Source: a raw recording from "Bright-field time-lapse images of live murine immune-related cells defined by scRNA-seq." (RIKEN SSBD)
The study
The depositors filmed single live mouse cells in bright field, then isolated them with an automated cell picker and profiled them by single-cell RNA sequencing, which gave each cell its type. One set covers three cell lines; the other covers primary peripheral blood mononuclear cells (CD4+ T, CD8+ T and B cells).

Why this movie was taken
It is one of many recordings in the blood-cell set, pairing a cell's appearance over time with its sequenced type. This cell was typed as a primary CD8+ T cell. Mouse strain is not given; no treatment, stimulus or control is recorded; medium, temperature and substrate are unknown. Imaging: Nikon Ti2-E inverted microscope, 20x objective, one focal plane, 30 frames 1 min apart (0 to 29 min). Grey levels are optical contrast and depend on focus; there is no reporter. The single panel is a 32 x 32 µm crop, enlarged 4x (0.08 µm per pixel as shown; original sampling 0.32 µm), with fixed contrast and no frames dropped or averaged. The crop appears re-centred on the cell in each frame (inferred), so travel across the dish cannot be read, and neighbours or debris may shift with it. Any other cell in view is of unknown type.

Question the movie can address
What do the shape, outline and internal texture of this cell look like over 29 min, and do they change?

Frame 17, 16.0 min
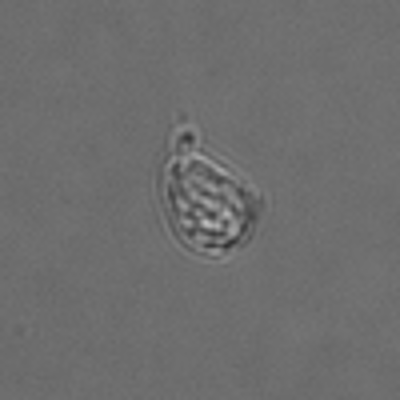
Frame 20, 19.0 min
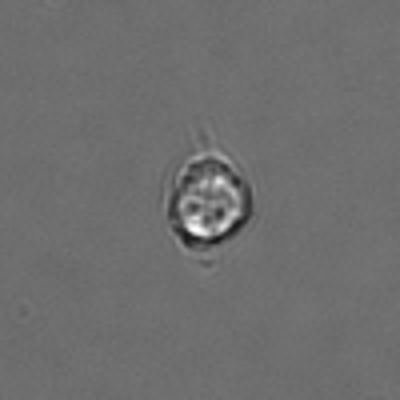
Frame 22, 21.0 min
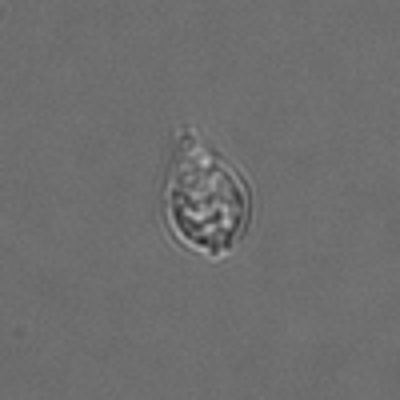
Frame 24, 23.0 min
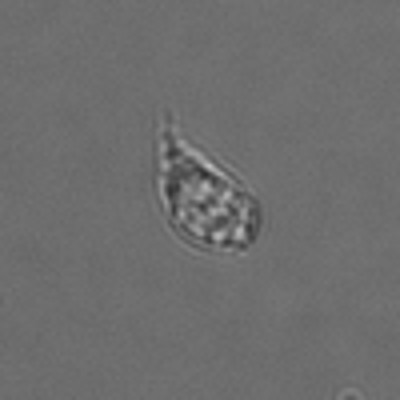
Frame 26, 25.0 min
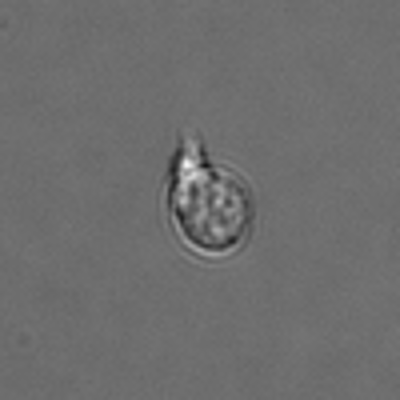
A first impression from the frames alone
The halt spans the life of one narrow process, and travel resumes after it is lost. Seen: travel nearly stops at 16 min, when the knob appears. The process persists on about the same side until 25 min, the body makes excursions at 19 and 23 min and returns, the process is replaced by a lobe at 26 min, and the body leaves by 28-29 min. Known: a uropod normally trails a moving cell, and adherent tethers can hold leukocytes. Inference: this process may act as an elastic anchor that stops locomotion, so its loss would release the cell. The reverse is also possible: a stalled cell may simply have time to grow a process.

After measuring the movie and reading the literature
T cell stalls while a thin tail shows
One mouse killer T cell that had been crawling stayed within about 3 micrometres for some nine minutes while it carried a thin tail, then moved off after the tail was gone; this movie cannot tell whether the tail held the cell, and two other T cells with narrow tails kept moving.

Untested first: cause. Nothing here reports adhesion, and the one mechanical test I could run, whether the tip is fixed, failed its control. A synthetic fixed tip was recovered only at high contrast; at lower contrast fixed and moving tips looked alike. I withdraw my earlier claim that the tip wanders and does not stretch.

Seen, in one cell and one event: the halt. The crop follows the cell, but the background can be matched between frames, and debris confirms the match to about 0.1 um. The cell crawls 19 um net in 15 min, ends the 16-25 min interval 0.3 um from where it began it, within a 2.7 um range, and leaves by 5.8 um in the last three minutes. It still steps 1.2 um/min, with excursions at 19 and 23 min that return. Shuffling gives so small a net displacement rarely (p=0.009), so low a step length less rarely (p=0.19). Re-centring cannot produce this, because it is removed by the registration; frames are neither dropped nor averaged. One focal plane can hide the tip and its attachment.

The process keeps to one side during the stall, starts where the rear lay, and gives way to a lobe at 26 min.

For an anchor: the timing, the returns after excursions, and a link in this cell between greater extension and a smaller next step, which holds outside the stall too (Spearman -0.51, n=20). Against: brief slow steps without the process (6 of 20, against 5 of 9 inside), a sideways exit with no visible recoil or remnant, and two other cells with narrow processes that keep moving, 0 and 1 of 29 steps under 2 um/min. One of these, same-plate and CD4+, has it trailing in 13 of 14 scored steps; the other, CD8+, has it mostly leading and is a poor match. Round cells move in three movies, so drift may inflate all these speeds, and under drift something, body or rear, might hold the present cell.

The record has no paper. That an attached rear restrains a T cell until it ruptures is published for calpain-inhibited human cells, whose untreated controls migrate with a lifted uropod (PMC2994845); spontaneous pauses are published too (PMC5747518). At most one untreated mouse example would be new.

I conclude that the halt and its coincidence with the process are real, and that the movie cannot say whether the process holds the cell. An ordinary pause with a persisting uropod-like rear is somewhat favoured (about 50%) over an anchor (about 25%). Uropod identity is inferred from shape.

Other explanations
1. Rear process anchors the cell, as proposed: about 25%. For: timing; the process starts where the rear lay at 15-16 min; body returns after both excursions; extension precedes small steps in this cell; without 19 and 23 min the tip readings move little with the body (r -0.14) and length rises with excursion (r 0.54, n=8). Against: no visible recoil or remnant, sideways departure, a same-plate cell moving with a trailing process (1 of 1). The tip test decides nothing either way.
2. The body itself adheres and the process is free: about 15%. For: round cells in other movies move steadily, median 5-7 um/min, on similar bearings, as in drift, while this cell stays. Against: the process points up, but that drift is down and right, so a free tail should point the other way. The same geometry would suit an upstream anchor; flow in this well is unknown.
3. Chance grouping of a stop-go walk with a process: about 8%. Shuffle p 0.009-0.19 depending on the measure.
4. Artefact of re-centring, stage or repeated frames: under 2%. Debris and background agree to about 0.1 um; no repeated frames.

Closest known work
PMC2994845 (nearest; passages read): with calpain or Ca2+ entry inhibited, human T cells on ICAM-1 keep the rear attached, grow thin LFA-1-bearing rear extensions, slow down, and are released when the link ruptures; the authors state that the attached rear restrains the front. Same: the proposed mechanism. Differs: inhibited human cells on a known ligand, many cells, labelled LFA-1; their untreated controls migrate with a detached uropod. Left as new: at most one untreated primary mouse CD8+ example, with attachment unproven.
PMC8058417 (passages read): the rear of human effector T cells is less adhesive than the front on ICAM-1, more adhesive via VLA-4; uropods are often detached on ICAM-1. Same: adhesiveness of the rear. Differs: beads under flow, no link to a pause.
PMC5747518 (passages read): T cells pause spontaneously, with Orai1 Ca2+ signals, without cell contact or antigen. Same: spontaneous pauses. Differs: confinement or lymph node; no process during pauses in the passages read.
PMC3619129, PMC2808253, PMC3153890, PMC3428288 (not opened; abstracts in search results): uropod formation, stability and retraction in T cells.

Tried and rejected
Tip tracking by outermost point was noisy; tip tracking by row contrast failed a synthetic control at low contrast, so my earlier statement that the tip is not fixed and does not stretch is withdrawn. The first multi-gap trajectories of the faster movies were unreliable (false steps up to 164 um) and were replaced by single-gap registration; in plate6_64 true pairs have peak ratios 1.33-2.43 against 1.01-1.22 for far-apart pairs. The opening step missed many processes in plate2_91; maximum radius was used instead, but there it exceeds 7 um in nearly all frames (26 and 28 of 30), so with/without contrasts are weak. Subtracting a guessed drift (3.8, 5.2 um/min, from round cells on other plates) leaves both cells moving at median 7.8 and 7.2 um/min, with 1 and 0 steps under 2; it is only a rough check.

